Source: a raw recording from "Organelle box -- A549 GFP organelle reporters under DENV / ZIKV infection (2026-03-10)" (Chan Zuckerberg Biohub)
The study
Live A549 human lung adenocarcinoma cells, each well carrying one GFP-tagged organelle marker, were imaged in 3D every 6 h on a spinning-disk confocal, in wells given dengue virus or Zika virus and in two uninfected control wells. The collection records organelle markers and label-free cell structure over time under these conditions; nobody chose this field for what it shows.

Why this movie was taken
It is one of 16 fields with this marker from dengue well C3; fields of one well may overlap and are not independent replicates. Left: GFP-tagged ACTB (actin cytoskeleton), a maximum projection that may not span the cells' whole depth, shown with gamma 0.7, so the brightest parts can saturate. Right: label-free phase reconstructed from brightfield, one plane. Scale 0.353 µm per pixel. Four frames, at 0, 6, 12 and 18 h after the first; filming began a few hours after virus was added, and the dose is not given. No channel reports which cells are infected. Cells can move, divide or detach unseen between frames. Bleaching, drift and focus are not corrected.

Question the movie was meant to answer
Do the GFP-actin signal, cell shape and cell number change over 18 h in a dengue-treated well, and if so, how does this compare with uninfected and Zika fields?

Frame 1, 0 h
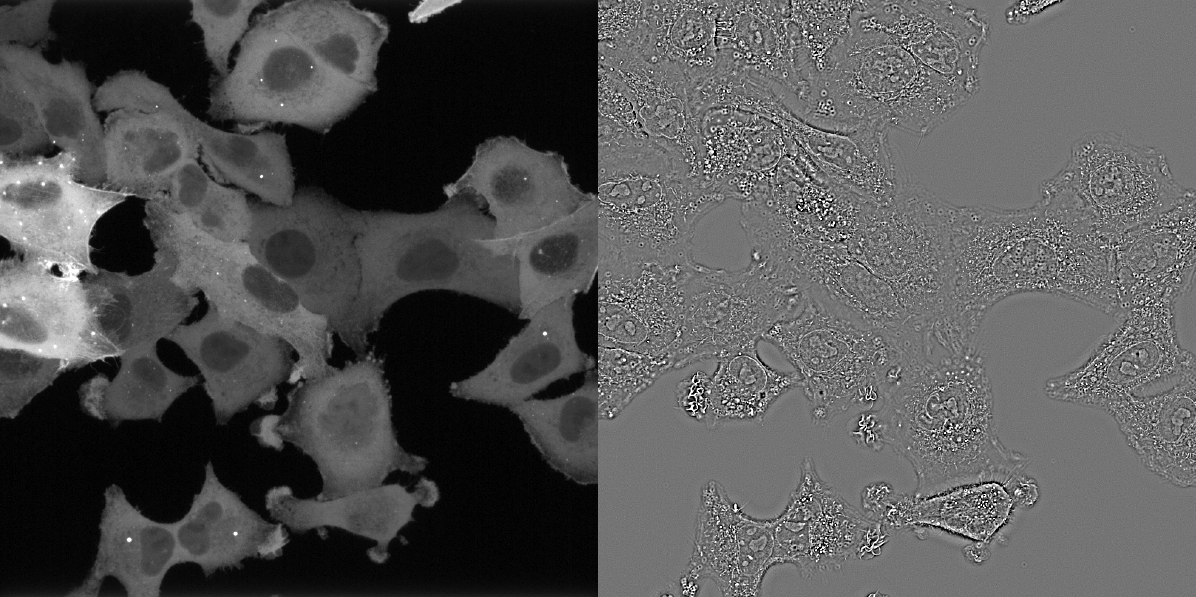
These are A549 lung epithelial cells, spread as a loose, subconfluent sheet with open gaps. Actin cycles between soluble monomers and filaments that push out edges, brace the cortex and, with myosin, pull on adhesions. GFP-ACTB joins both pools, so much of its even cytoplasmic haze is probably unpolymerised actin, with nuclei darker. Filaments stand out where cells work mechanically: the two brightest neighbours carry cables along concave edges beside a gap, fine fibres and spiky margins, as expected of cortex under tension between anchor points. Their brightness more likely reflects higher reporter expression than more filaments. Compact puncta in several cells could be actin-rich vesicles or reporter aggregates; the frame cannot say which.

Dengue enters by endocytosis and replicates on remodelled ER membranes; in other work, flaviviruses also alter actin and can eventually kill cells. The series asks whether this shows as changed actin, shape or cell number.

At this point, already hours after virus addition, most cells are flat and attached, with clear nuclei and nucleoli in phase. A narrow, high-contrast cell near the bottom has knobby, actin-containing protrusions, and neighbours bear similar ruffled or blebbed tufts. These could be motility, retraction or early stress; infection status is unknown, and uninfected fields are needed for comparison.

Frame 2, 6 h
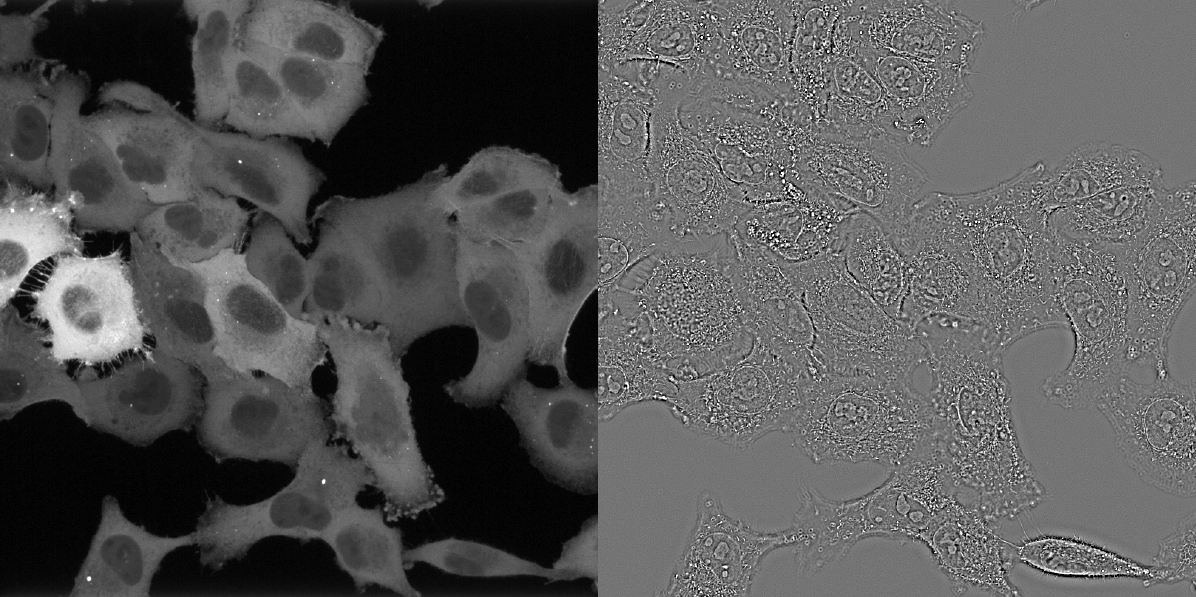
The cells are still remodelling and migrating rather than collapsing. One of the two strongly expressing cells, probably the lower, has contracted to roughly 950 µm² beside its old position, partly over its former footprint and partly where a dimmer neighbour lay; six unseen hours leave its identity uncertain. The gap the pair bordered has been mostly filled by dimmer neighbours. The compact cell has exchanged long edge cables for a fringe of fine actin fibres, some reaching toward its bright neighbour. These are probably retraction fibres, membrane tethers left at old adhesions as myosin pulls the margin in; filopodia are an alternative. Thickening could add to its brightness in projection. Its dark, paired or lobed nuclear profile argues against mitosis at this moment.

Most other cells remain flat with clear nuclei, and the sheet has spread to cover more of the field with no obvious net loss. The conspicuous knobby tufts have largely gone, favouring reversible ruffling or retraction over progressive death, although one elongated cell has a beaded margin. It is probably the large cell that bore tufts at 0 h, since both have an unusually bright nuclear region. Extra nuclei in the upper and right groups could reflect division or arrivals. Nothing here is specific to dengue.

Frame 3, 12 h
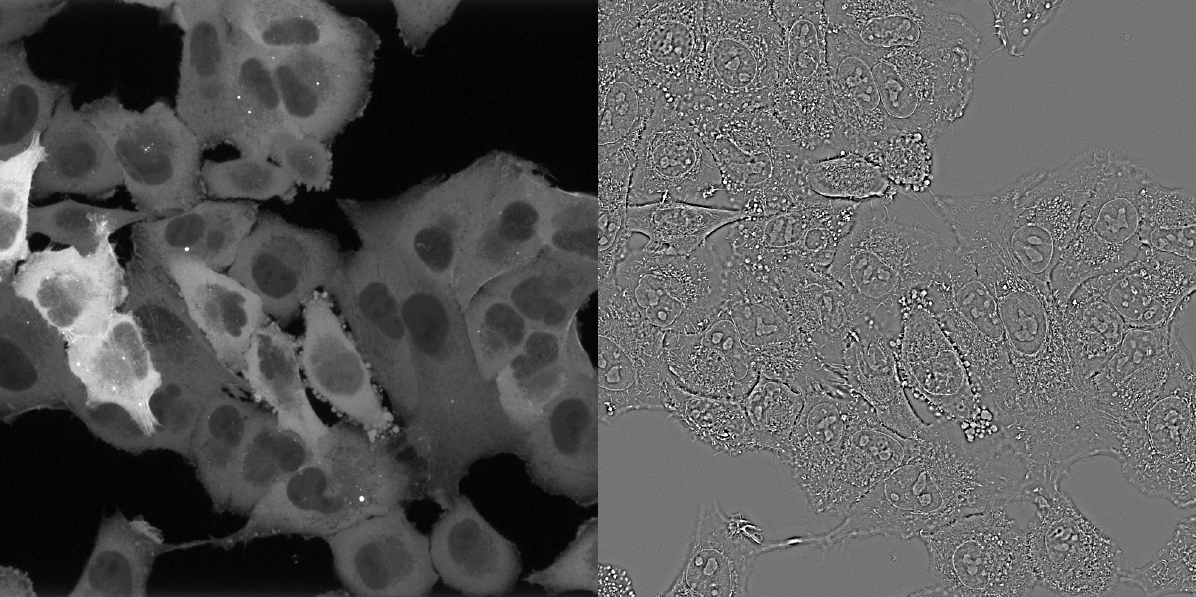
The cells are still dividing and rearranging. Where one compact, strongly expressing cell sat at 6 h, two similarly bright cells now abut, while a third remains at the field edge. Inherited reporter makes division the likeliest source, though a bright neighbour could have moved in. The fringe of retraction fibres has largely gone; these cells have respread, with fine actin fibres at their contact and bundles converging on a pointed end, probably traction on adhesions. The moderately bright cell beside them has probably divided too, since two such cells now lie in line. Below the upper group, two small, touching cells of matched actin signal replace one broad cell. They are probably new daughters still respreading, and the blebs on one may be ordinary, since blebs also form during cytokinesis and spreading in other cells [PMC6391022].

The elongated cell with a beaded margin at 6 h has probably narrowed and now carries knobby blebs around its whole edge, without a matching partner. Blebs form where pressure lifts membrane off weakened cortex, so sustained stress is more plausible here; this weakens my earlier suggestion that the knobs were simply resolving. Elsewhere, broad flat cells have spread into the right-hand gap, and a thin tether spans the lower gap. There is no widespread loss, and the blebbing cannot be attributed to dengue from this field.

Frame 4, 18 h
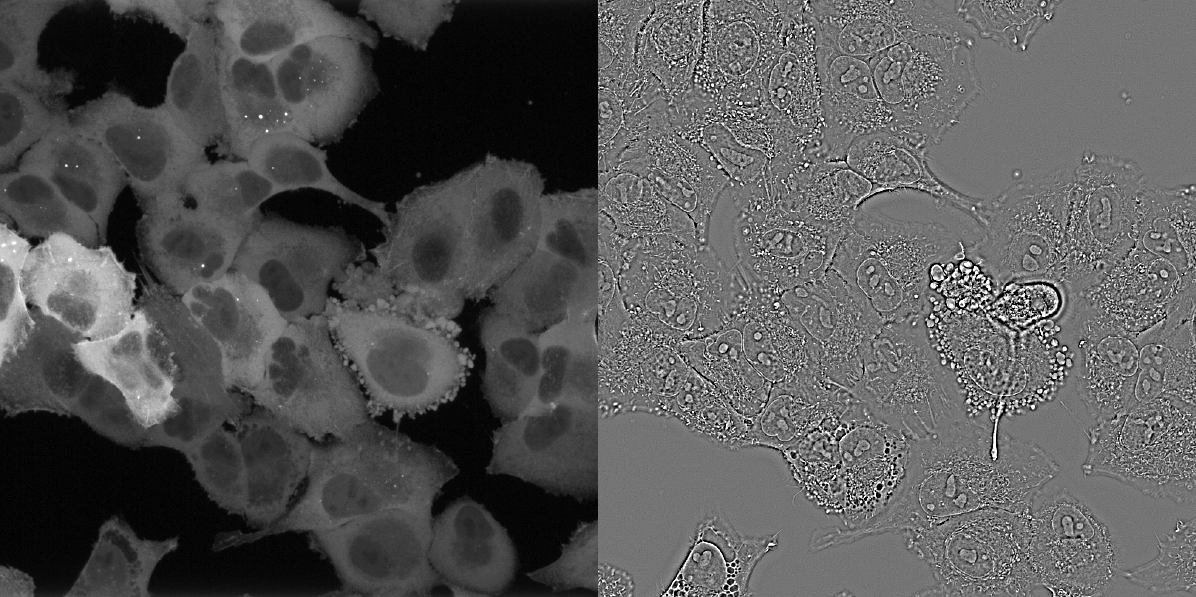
The sheet is now losing integrity locally, while most cells stay attached. Broad, flat cells bridged to the right-hand group at 12 h; a gap has opened there, and two of their nuclei are no longer found in spread cells. In their place lie a refractile, rounded body and a mass of blebs, both with dim actin signal close to that of the lost flat cells. Two bridging cells have probably retracted and may be dying, though rounding for division or unseen migration is possible. Against them lies a swollen cell edged with blebs, probably the elongated blebber, whose cytoplasm is brighter. Its actin signal and smooth-edged nucleus persist, so it looks severely stressed but not yet lysed. The compact pair under the upper group has respread, as expected of daughters leaving mitosis, so blebbing need not be terminal.

Cells at two places along the lower margins now contain many vacuoles. These are optically less dense than the cytoplasm and the larger ones exclude GFP-actin, so they are probably fluid-filled, such as swollen endosomes, macropinosomes or ER, rather than lipid droplets. Zika virus causes such vacuolation in other cells [PMC7508361], but so can other stress.

The bright cells still remodel: one is now wedge-shaped, its convergent bundles replaced by fine, broad-edge protrusions. Two moderately bright cells keep strongly lobed nuclei, which could follow faulty mitosis. This field alone cannot show whether dengue contributes.

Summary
These A549 cells hold a loose sheet by balancing actin-driven protrusion and adhesion against myosin contraction; GFP-ACTB shows both filaments and soluble monomer. At 0 h most cells were flat, and two strongly expressing neighbours carried cables along a gap. By 6 h one, probably the lower, had contracted beside its old position, fringed with probable retraction fibres, while dimmer neighbours filled most of the gap. By 12 h two abutting bright cells lay there, most simply daughters, and they had respread. A second touching pair, one partner blebbed, replaced a single broad cell below the upper group and had respread by 18 h, so its blebs were probably post-mitotic. By eye, nuclei rose from the mid-twenties at 0 h to the high thirties at 12 h, through division, arrivals or both, with no clear rise afterwards. One cell, probably tufted at 0 h, progressed from a beaded margin to blebs at 12 h and a swollen, heavily blebbed form at 18 h. Beside it two flat bridging cells probably retracted into compact, blebbed bodies, opening a gap, and cells at two lower margins became vacuolated. Most cells stayed attached.

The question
Partly answered. Cell shape and actin arrangement change: the bright cells remodel throughout, and lasting blebbing, retraction and vacuoles are strongest at 18 h. Cell number shows no net loss; cells covered 56, 64, 71 and 70% of the field, though migration and unseen detachment blur this. Median GFP-actin brightness within cells fell about 14%, against 5–11% in three uninfected fields and about none in one other dengue field and one Zika field, so this is no clear dengue effect; bleaching and focus are uncorrected. In those comparison fields coverage also rose: uninfected from 42–47% to 61–66%, other dengue 44 to 64%, Zika 40 to 54%. Tufts, a heavily blebbed cell at 0 h and lobed or multiple nuclei occur without virus. Heavily vacuolated cells appeared at 18 h in the other dengue field, and vacuolated or disintegrating cells in the Zika field; none comparable was seen in the uninfected fields, only scattered small vesicles. This hints at a late virus-associated stress, but rests on a few cells in few fields, with infection unmarked. Dengue is neither shown to be the cause nor excluded.

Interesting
1. The swollen blebbing cell at 18 h keeps its actin signal and a large, smooth-edged nucleus, beside two compact bodies with dimmer signal. This fits non-apoptotic injury or sustained blebbing of one cell next to two collapsing neighbours better than late apoptosis of a single cell, with low to moderate confidence. Minute-scale imaging with caspase-3/7 and membrane-integrity dyes, then dengue NS1 or dsRNA staining, would test it.

2. Vacuoles appear conspicuously at two places along the lower margins only at 18 h. They are optically less dense than cytoplasm and the larger ones exclude GFP-actin, which favours fluid-filled endosomes, macropinosomes or dilated ER over lipid droplets. In Zika-infected muscle cells such vacuolation accompanies paraptosis-like death [PMC7508361]; whether that applies here is a guess. LAMP1 and ER markers, dextran uptake and viral staining, counted across all infected and control fields, would separate these.

3. Lobed or multiple nuclei recur, some already at 0 h and strikingly in two moderately bright cells at 12 and 18 h. Uninfected fields also show strongly lobed nuclei and a multinucleate cell, which argues against a need for virus. Mitotic errors, A549 genome instability or GFP-actin disturbing cytokinesis remain possible. Confidence is moderate for the shapes and low for the cause. DNA-labelled time-lapse across expression levels and untagged cells would test it.

